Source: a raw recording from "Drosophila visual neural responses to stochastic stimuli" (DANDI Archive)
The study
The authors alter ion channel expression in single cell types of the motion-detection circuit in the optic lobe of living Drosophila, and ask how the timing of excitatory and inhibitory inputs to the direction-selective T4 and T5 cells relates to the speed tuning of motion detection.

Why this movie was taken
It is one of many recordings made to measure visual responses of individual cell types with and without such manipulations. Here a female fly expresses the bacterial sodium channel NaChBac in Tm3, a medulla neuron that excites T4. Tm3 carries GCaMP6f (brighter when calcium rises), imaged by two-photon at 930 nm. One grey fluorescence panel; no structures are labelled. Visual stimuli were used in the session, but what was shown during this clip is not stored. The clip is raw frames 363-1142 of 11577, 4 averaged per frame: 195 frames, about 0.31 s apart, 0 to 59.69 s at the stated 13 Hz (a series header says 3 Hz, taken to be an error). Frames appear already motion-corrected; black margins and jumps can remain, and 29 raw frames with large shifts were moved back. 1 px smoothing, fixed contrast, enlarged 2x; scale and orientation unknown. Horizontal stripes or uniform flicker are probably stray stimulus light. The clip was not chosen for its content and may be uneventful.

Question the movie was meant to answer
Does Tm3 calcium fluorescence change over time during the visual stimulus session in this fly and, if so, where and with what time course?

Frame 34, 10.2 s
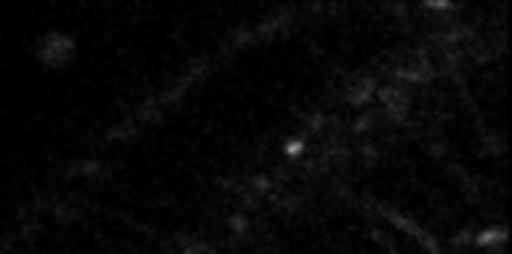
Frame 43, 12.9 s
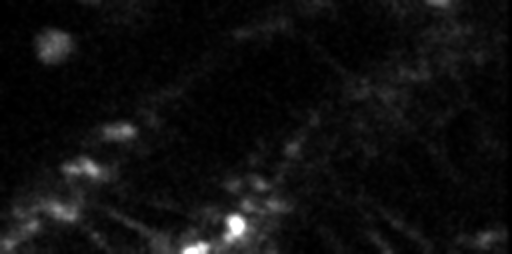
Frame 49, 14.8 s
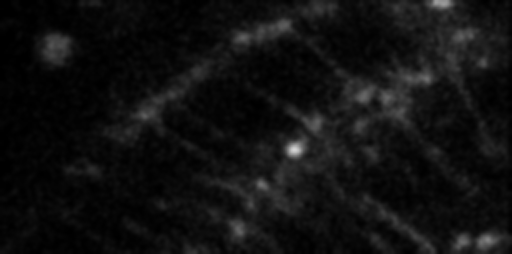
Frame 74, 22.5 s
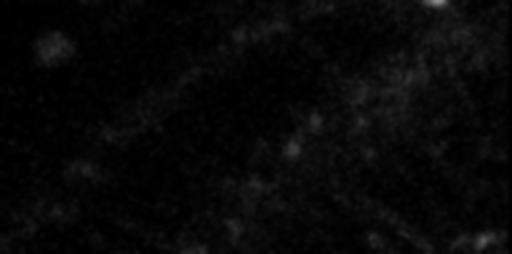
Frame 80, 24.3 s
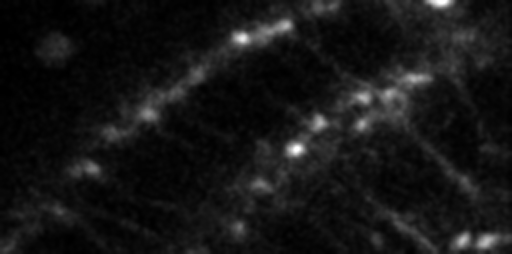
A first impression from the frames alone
A two-part motif repeats: weak mid-row activity, then a stronger response restarting at the opposite end. Seen: at 10.2-12.0, 39.1-41 and 49.2-51.1 s calcium rises first in the same small group of mid-row inner swellings. Each time, about 2-3 s later, a stronger response begins at the opposite end (12.3-12.9, 42.5-42.8, 51.4-51.7 s). The weak stage drifts toward the diffuse end at 10-12 and 49-51 s. The pairs 39.1/49.2 s and 40.6/51.1 s look very similar. The notes treat 39.1-42.2 and 42.5-44.0 s as separate events, but they may be the same motif with a sweep that does not reach the diffuse end. Inference: a weak leading contrast followed by a strong edge on the display could produce this, as could a local excitability hotspot, perhaps aided by NaChBac. The weak drift from mid-row to the far end seems slower (about 1.6-1.9 s) than the strong sweep over that stretch (about 0.6-1 s), which argues against one stimulus at one constant speed.

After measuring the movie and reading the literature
Weak-then-strong calcium sequence, probably driven by repeating stimulus
In one fly, a faint brain response came about two seconds before a strong travelling response in two of six episodes, and the strong part repeated so exactly 39 seconds later that it is probably driven by the visual display; the cause of the faint part is untested.

Tests that matter most cannot be run: there is no stimulus log, no full recording, no darkness or wild-type control. One test came out against a stronger claim: the weak stage, taken alone, does not repeat as a specific spatial pattern.

Tm3 neurons respond to brightening. Here both arbor rows are nearly silent between six episodes. The first reader saw weak mid-row activity, then a strong response restarting at the opposite end. That is present in 2 of 6 episodes, with strong lower-left sweeps 2.1-2.5 s after the weak onset (10.2→12.6 and 49.2→51.7 s). The weak stage is real: row mean 0.8-1.0 dF/F, against a quiet maximum of 0.17.

Several details fail. Different swellings lead at 10 s and at 39/49 s. Most regions rise nearly together. The slow drift appears at 10 s, not clearly at 49 s. The 39 s episode is a different sequence; at 22.5 s both stages start from the upper right; at 31.4 s there is no prelude.

The strong sweep at 10 s and that at 49 s match at exactly 127 frames (r=0.95, first of 128 placements), even after removing the shared time course (0.86, first of 128). The weak stage starts at the same phase, but its pattern match is only 0.73, second of 128, with a spatial residual of 0.32, seventh. So a repeating drive is well supported for the sweep and only probable for the prelude, with a single repeat.

A second fly, with slo RNAi, overlaps the first part of this clip on the raw-frame clock. It shows 4 s-period whole-field responses, then sweeps within about 0.2 s of the three overlapping ones here, with direction reversing between the first two in both flies. A shared script of flashes and moving edges is the simplest reading; that is inference.

The cause of the weak stage is untested. Contrast onset, light elsewhere on the screen or a second edge could all do it. The slo fly lacks it at 38-40 s, where a scaled prelude would have been detected in 89% of trial windows, but it shows a small early rise at 50 s. One fly per genotype cannot separate NaChBac from eye position or plane.

Averaging limits timing to 0.31 s, and registration blacks out the upper right during strong onsets, but preludes are in unshifted frames. The nearest opened paper, PMC13211874, shows medulla feedback neurons responding to moving ON edges. The source paper was unreadable. Mostly ordinary stimulus-driven activity.

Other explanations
1) Local hotspot or spontaneous NaChBac activity causing the weak stage: about 0.15. For: NaChBac fly only, absent in slo fly, pattern not specific, leaders change. Against: same onset phase in both episodes; flat quiet gaps (maximum 0.17). As cause of the strong sweep: <0.05.
2) Two stimuli (weak contrast or opposite-polarity edge, then strong edge) in one epoch: about 0.3; a sub-case of the best explanation, not separable without the log.
3) Scattered light or reflection reaching the eye before the direct edge: about 0.25, also a sub-case. For: the 10 s early pattern correlates 0.55 with the clip's first response, probably a whole-field flash. Against: the same for 49 s is -0.2.
4) Stray light into the detector: <0.05; background patches change -6 to +11 units inconsistently, but they contain scattered fluorescence, so the test is weak.
5) Registration artefact: not for the prelude (unshifted frames); jumps occur in strong onset and are probably triggered by the changing pattern (inference).
6) Z-drift could change which swellings lead after ~39 s; untested.

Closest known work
Nearest opened: PMC13211874 (passages read). C2/C3, feedback neurons of the same circuit, respond in calcium to moving ON but not OFF edges, in eight directions without direction preference. Same: medulla responses to moving edges. Differs: other cell types, no weak-before-strong sequence in the passages read. Left as possibly new: only a weak early Tm3 response in a NaChBac fly, unexplained.
PMC5737883 (passages read): cites electrophysiology in which Mi1 and Tm3 keep a luminance component of 10-20% of the transient peak; the prelude is about 11-13% of the sweep peak here. Differs: voltage, no spatial sequence; the numerical match is only suggestive.
PMC10673857 (passages read): Tm3 calcium responses to expanding UV discs; notes screen scattering. Differs: no such motif seen.
PMC12487611 (passages read): NaChBac commonly overexcites neurons but lowers excitability in Kenyon cells. Differs: not optic lobe.
PMC8371135 (passages read): receptive-field surrounds of T5 inputs; not Tm3.
PMC4243710: not in the collection.

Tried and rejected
Prelude alone as a specific repeating pattern: rejected (rank 2 of 128; spatial residual rank 7). My earlier reliance on 'prelude best at zero lag' was within ±6 frames only. One motif in all three cited episodes: rejected (0.61 for 10 against 39 s). Prelude before every sweep: rejected (none at 31.4 s). General slow drift: not supported at 49 s. Duplicate frames: amplitudes differ (row-mean peak 8.9 against 6.1). Lag scan of main against slo: r=0.81 at -0.2 s but 0.84 at 11.5 s with shorter overlap (73 against 118 samples), so the clock match rests on three event times plus direction reversal. Mean trace alone is also unspecific (rank 2-5).

